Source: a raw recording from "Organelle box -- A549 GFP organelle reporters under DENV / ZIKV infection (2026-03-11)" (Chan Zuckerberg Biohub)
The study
Live human lung adenocarcinoma A549 cells, each well carrying one of six GFP-tagged organelle markers, were filmed in uninfected wells and in wells given Dengue or Zika virus. For this marker there are 9 Zika fields (well D6), 9 Dengue fields (C6) and 17 uninfected fields (A6, B6). Fields of one well may overlap and are not independent replicates.

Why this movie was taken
It is one field of the Zika well, part of a systematic collection and not chosen for what it shows. Left: GFP-tagged GOLGA2, a Golgi marker, as a maximum projection that may not span the cells' whole depth; shown at reduced size with gamma 0.7 and fixed contrast, and the brightest parts can saturate. Right: the same field in label-free phase, one plane. Spinning-disk confocal, 0.353 µm per pixel. Four frames, at 0, 6, 12 and 18 h after the first; filming began a few hours after virus was added, dose not given. No channel reports which cells are infected. Cells can move, divide or detach unseen between frames. No correction for bleaching, drift or focus was added.

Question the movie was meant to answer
Do the distribution and brightness of the Golgi marker, and the cells' appearance in phase, change over 18 h in the Zika well, and how does this compare with the uninfected and Dengue wells?

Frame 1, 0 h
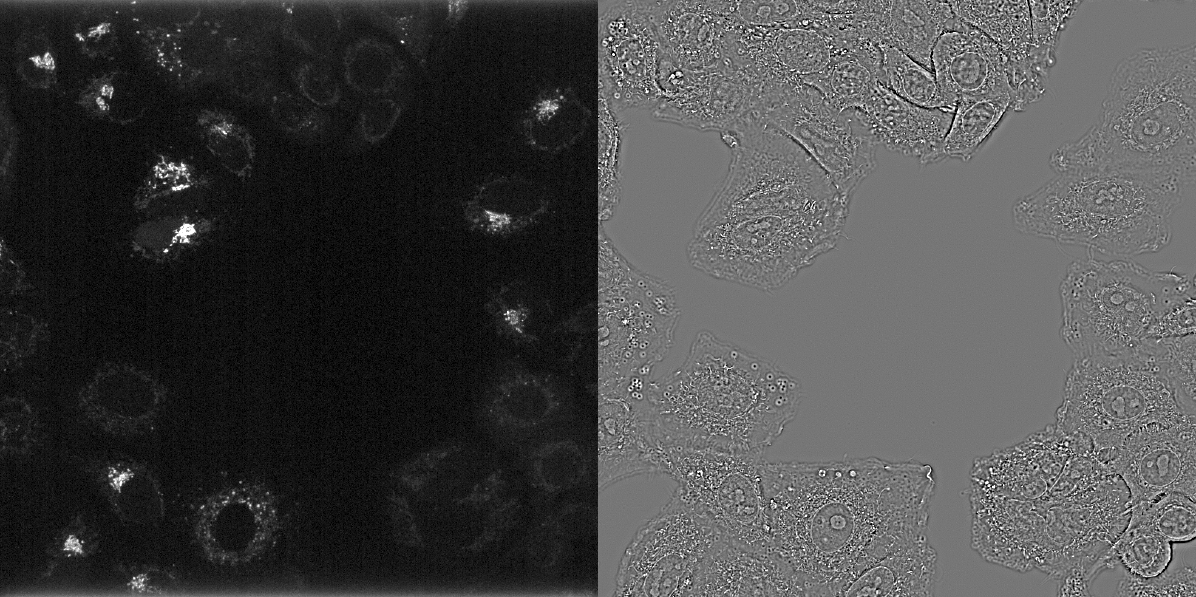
These A549 lung epithelial cells carry GFP-tagged GOLGA2 (GM130), a cis-Golgi matrix protein. It helps tether vesicles arriving from the ER and link Golgi stacks into a ribbon, which microtubules and dynein normally gather beside the nucleus near the centrosome. In other work, Zika virus replicates on remodelled ER membranes and its particles mature on their way out through the Golgi, so the experiment asks whether infection disturbs this organelle.

The cells already vary. Several hold the marker in a compact, bright cluster against one side of the nucleus, as expected of an assembled Golgi. The large flat cell at the lower edge of the gap instead has small puncta around its whole nucleus, so its Golgi is dispersed. That could reflect early infection, cell-cycle state, stress or normal variation. Other cells show only a faint perinuclear haze, probably from low marker expression, with some autofluorescence.

In phase, most cells are well spread and attached in islands around open substrate, with clear nuclei and nucleoli. Some contain round vesicles or droplets, and a rounded pair at lower right may have recently divided. Virus was added hours earlier and no channel identifies infected cells, so this is a starting point, not a pre-infection baseline.

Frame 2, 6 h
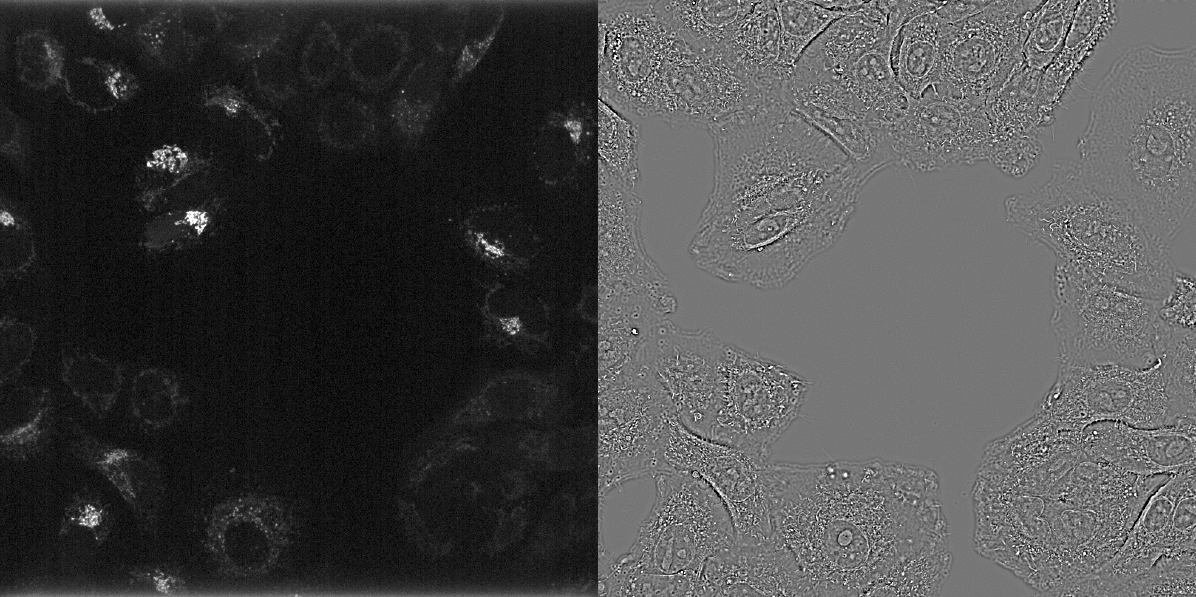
Most marker-bright cells kept their Golgi assembled through these 6 h, so this field shows no general Golgi breakdown. In the two neighbours beside the gap, GM130 remains a bright juxtanuclear cluster. The upper one has rearranged from a ragged patch with a bright bar into a rounder mesh, probably ordinary ribbon remodelling by microtubule-based transport. The lower one barely changed.

Individual cells differ. The large flat cell still has no compact Golgi; its perinuclear puncta are dimmer but remain discrete. A cell at lower left appears to have gone from a tight cluster to a dimmer streak as it elongated, and one at upper left shows a similar change. Neighbours stayed bright, so bleaching of the whole field is not enough to explain this; local focus, unlinking of the ribbon or replacement by another cell could.

The islands stay attached and mobile. Two faintly labelled nuclei now lie where one was clear at the left of the gap, suggesting division or an arriving neighbour. Where the rounded pair sat at lower right, two adjacent nuclei now lie in flatter, elongated cells, consistent with respreading after division. A small, rounded granular cell at the right edge could be mitotic or stressed. None of this identifies infection.

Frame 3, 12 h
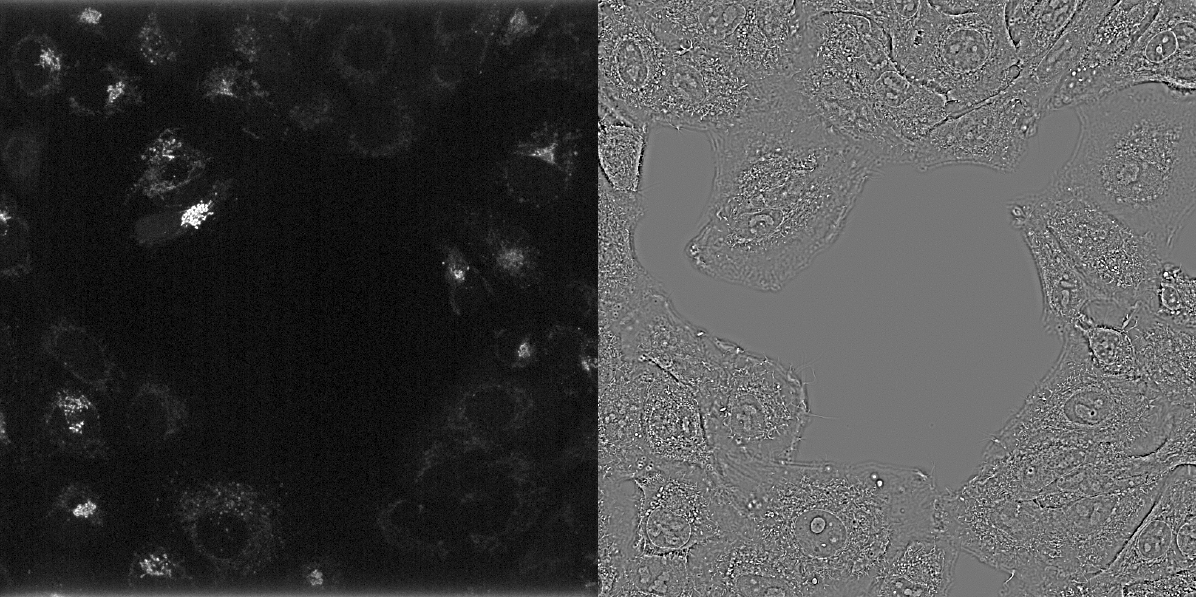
One cell's Golgi has come apart while its neighbour's stayed intact. In the upper cell of the pair beside the gap, the GM130 mesh has broken into pieces: its largest connected part fell from about 78 to 14 µm². The pieces cap and ring a granular, organelle-rich zone on one side of the nucleus, so the ribbon is probably unlinking or being pushed outward by whatever is gathering there. The cell remains flat and spread, arguing against mitotic breakdown, though late G2, stress or infection are possible. The lower cell keeps a dense, equally sharp cluster, so loss of focus is an unlikely explanation.

At lower left, a cell now carries two groups of bright puncta. It may be the earlier streak cell with its Golgi regathering, or an arriving neighbour; 6 h steps cannot settle this. At upper left, the cell whose Golgi had dimmed to a streak again has a bright compact cluster. The large flat cell still has discrete, dispersed puncta.

The sheet continues to close, with the lower islands now touching. At the right of the gap, a spindle-shaped cell and a small contracted cell, each with a small compact Golgi, lie close to where one cell had been; they could be daughters or arrivals. A granular cell persists at the right edge and its nucleus is clearly outlined, so it is not in mitosis. Zika's role cannot be judged from this field alone.

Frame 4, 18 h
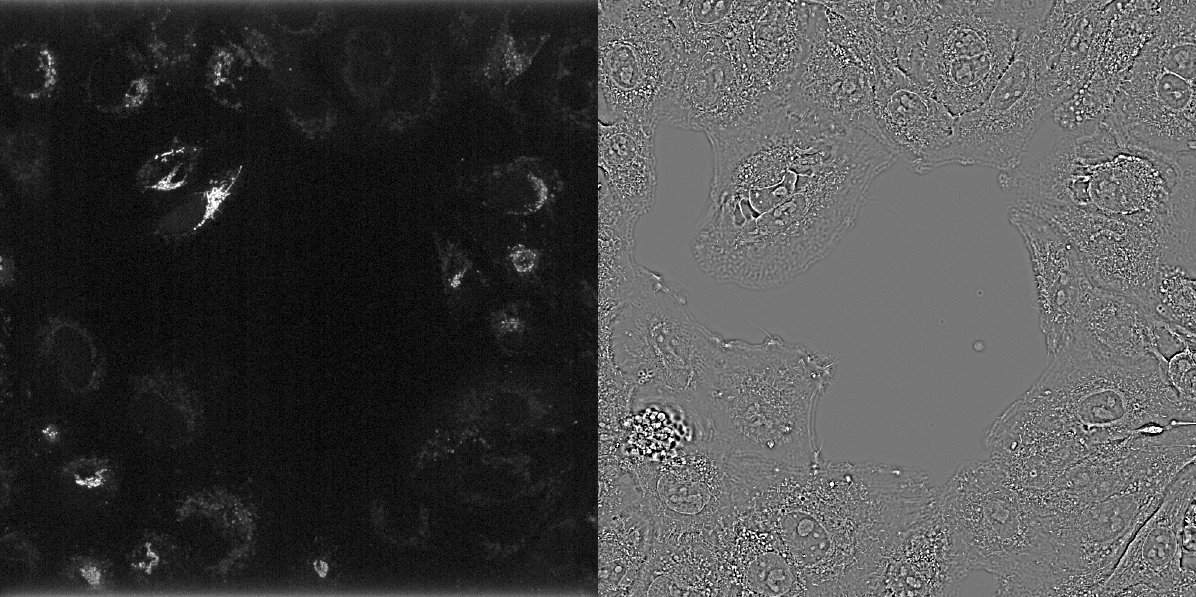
Golgis in several cells have been reshaped rather than lost, opening from compact clusters into bars, arcs and rings. In the upper cell of the pair beside the gap, the fragments seen at 12 h have partly regathered into bright bars flanking the granular zone by the nucleus, so that dispersal was at least partly reversible. In the lower cell, GM130 has stretched from a dense cluster into tapered strands along the nucleus. Arcs or open loops now replace compact clusters in three upper-left cells and one at upper right, and a ring replaces a hazy cluster in the cell below that one. The cause could be altered microtubule anchoring, local crowding or ordinary remodelling.

Phase now shows large, sharply bounded clear compartments at both ends of the pair's upper nucleus, and a vacuolated rim around the nucleus of the upper-right cell with the arc. These were not present at 12 h, after the pair's upper Golgi had already come apart, so they cannot have caused that first break-up; they may shape the Golgi now. Zika can cause ER-derived vacuoles in other work [PMC6971992], but their origin here is unknown.

At lower left, a cell has collapsed into a cluster of blebs, typical of apoptosis, with a small GM130 remnant. It may be the cell with two puncta groups at 12 h, which lay in almost the same place.

The large flat cell's Golgi remains dispersed. Vacuolation and death suggest growing stress, but nothing in this field ties them to Zika.

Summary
GM130 helps tether arriving vesicles and link Golgi stacks into a ribbon that microtubules and dynein gather beside the nucleus. In this field most marker-bright cells kept a recognisable juxtanuclear Golgi for 18 h, but its shape changed from cell to cell. In the pair beside the gap, the upper Golgi went from a ragged patch (0 h) to a mesh (6 h), to pieces ringing a granular zone by the nucleus (12 h), then to bright bars (18 h). The lower one stayed compact until 12 h and had stretched into strands by 18 h. By then several other compact Golgis had opened into arcs or rings. The large flat cell had dispersed puncta throughout. The islands remained largely attached and spread, cutting open substrate from about a third to a fifth of the field.

At 18 h, large clear compartments lay beside the pair's upper nucleus, and vacuoles rimmed a nucleus at upper right. They were not present at 12 h, after the pair's upper Golgi had already broken up, so they did not cause that break-up. One cell at lower left had blebbed, typical of apoptosis.

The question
Marker distribution changed in individual cells, most clearly between 6 and 18 h, without field-wide dispersal. At 18 h the bright Golgis here spread about 3.4 µm around their centres (median radius of gyration, 13 Golgis), against 2.3–2.4 µm in three uninfected fields and about 2.8–3.1 µm in a second Zika field and one Dengue field; at 0 h the fields overlapped. Some uninfected cells also had ring-shaped or scattered Golgis, so no single shape marks infection. Marker brightness within bright Golgis fell by roughly 15–20% in all six fields, uninfected included, which fits bleaching or an imaging change better than infection; saturation limits this. In phase, blebbed corpses appeared in both Zika fields and the Dengue field but in none of the three uninfected ones. Large clear compartments by 18 h were seen only in the Zika fields. A sharp ridge along the pair's lower nucleus at 6 h was gone at 12 h and is not clearly a vacuole. These differences suggest an effect of infection on Golgi spread and cell survival, but they compare a few fields from one Zika and one Dengue well, possibly overlapping. Without an infection marker, no single cell's change can be assigned to Zika, and nothing shown is specific to Zika over Dengue except, tentatively, the clear compartments.

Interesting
First, the pair's upper Golgi broke up around a granular zone before clear compartments appeared. In other work Zika replication vesicles and modified ER gather on one side of the nucleus, at the microtubule-organising centre, in A549 cells [PMC13288479]; such a mass could push Golgi stacks outward, but so could autophagic or endosomal crowding. I am confident of the order in this one cell, not of its cause. Frequent imaging with ER and endosome markers, then staining for double-stranded RNA or NS3, would test it.

Second, the large flat cell's Golgi is dispersed in all four frames, so mitosis is unlikely. Polyploidy, senescence or altered microtubule organisation could keep the ribbon open. The persistence is fairly certain; the causes are guesses. DNA content, centrosome and tubulin staining, and a senescence assay would test them.

Third, the neighbouring bright Golgis behave differently at 12 h although their nuclei seem to share one outer outline. They may be closely joined sister cells or one binucleate cell, in which case Golgi organisation would be controlled locally. A diffuse GFP haze over the lower nucleus but not the upper, in every frame, leans toward two cells. I am unsure which. A membrane dye and photobleaching of cytosolic GFP on one side would show whether the cytoplasm is shared.

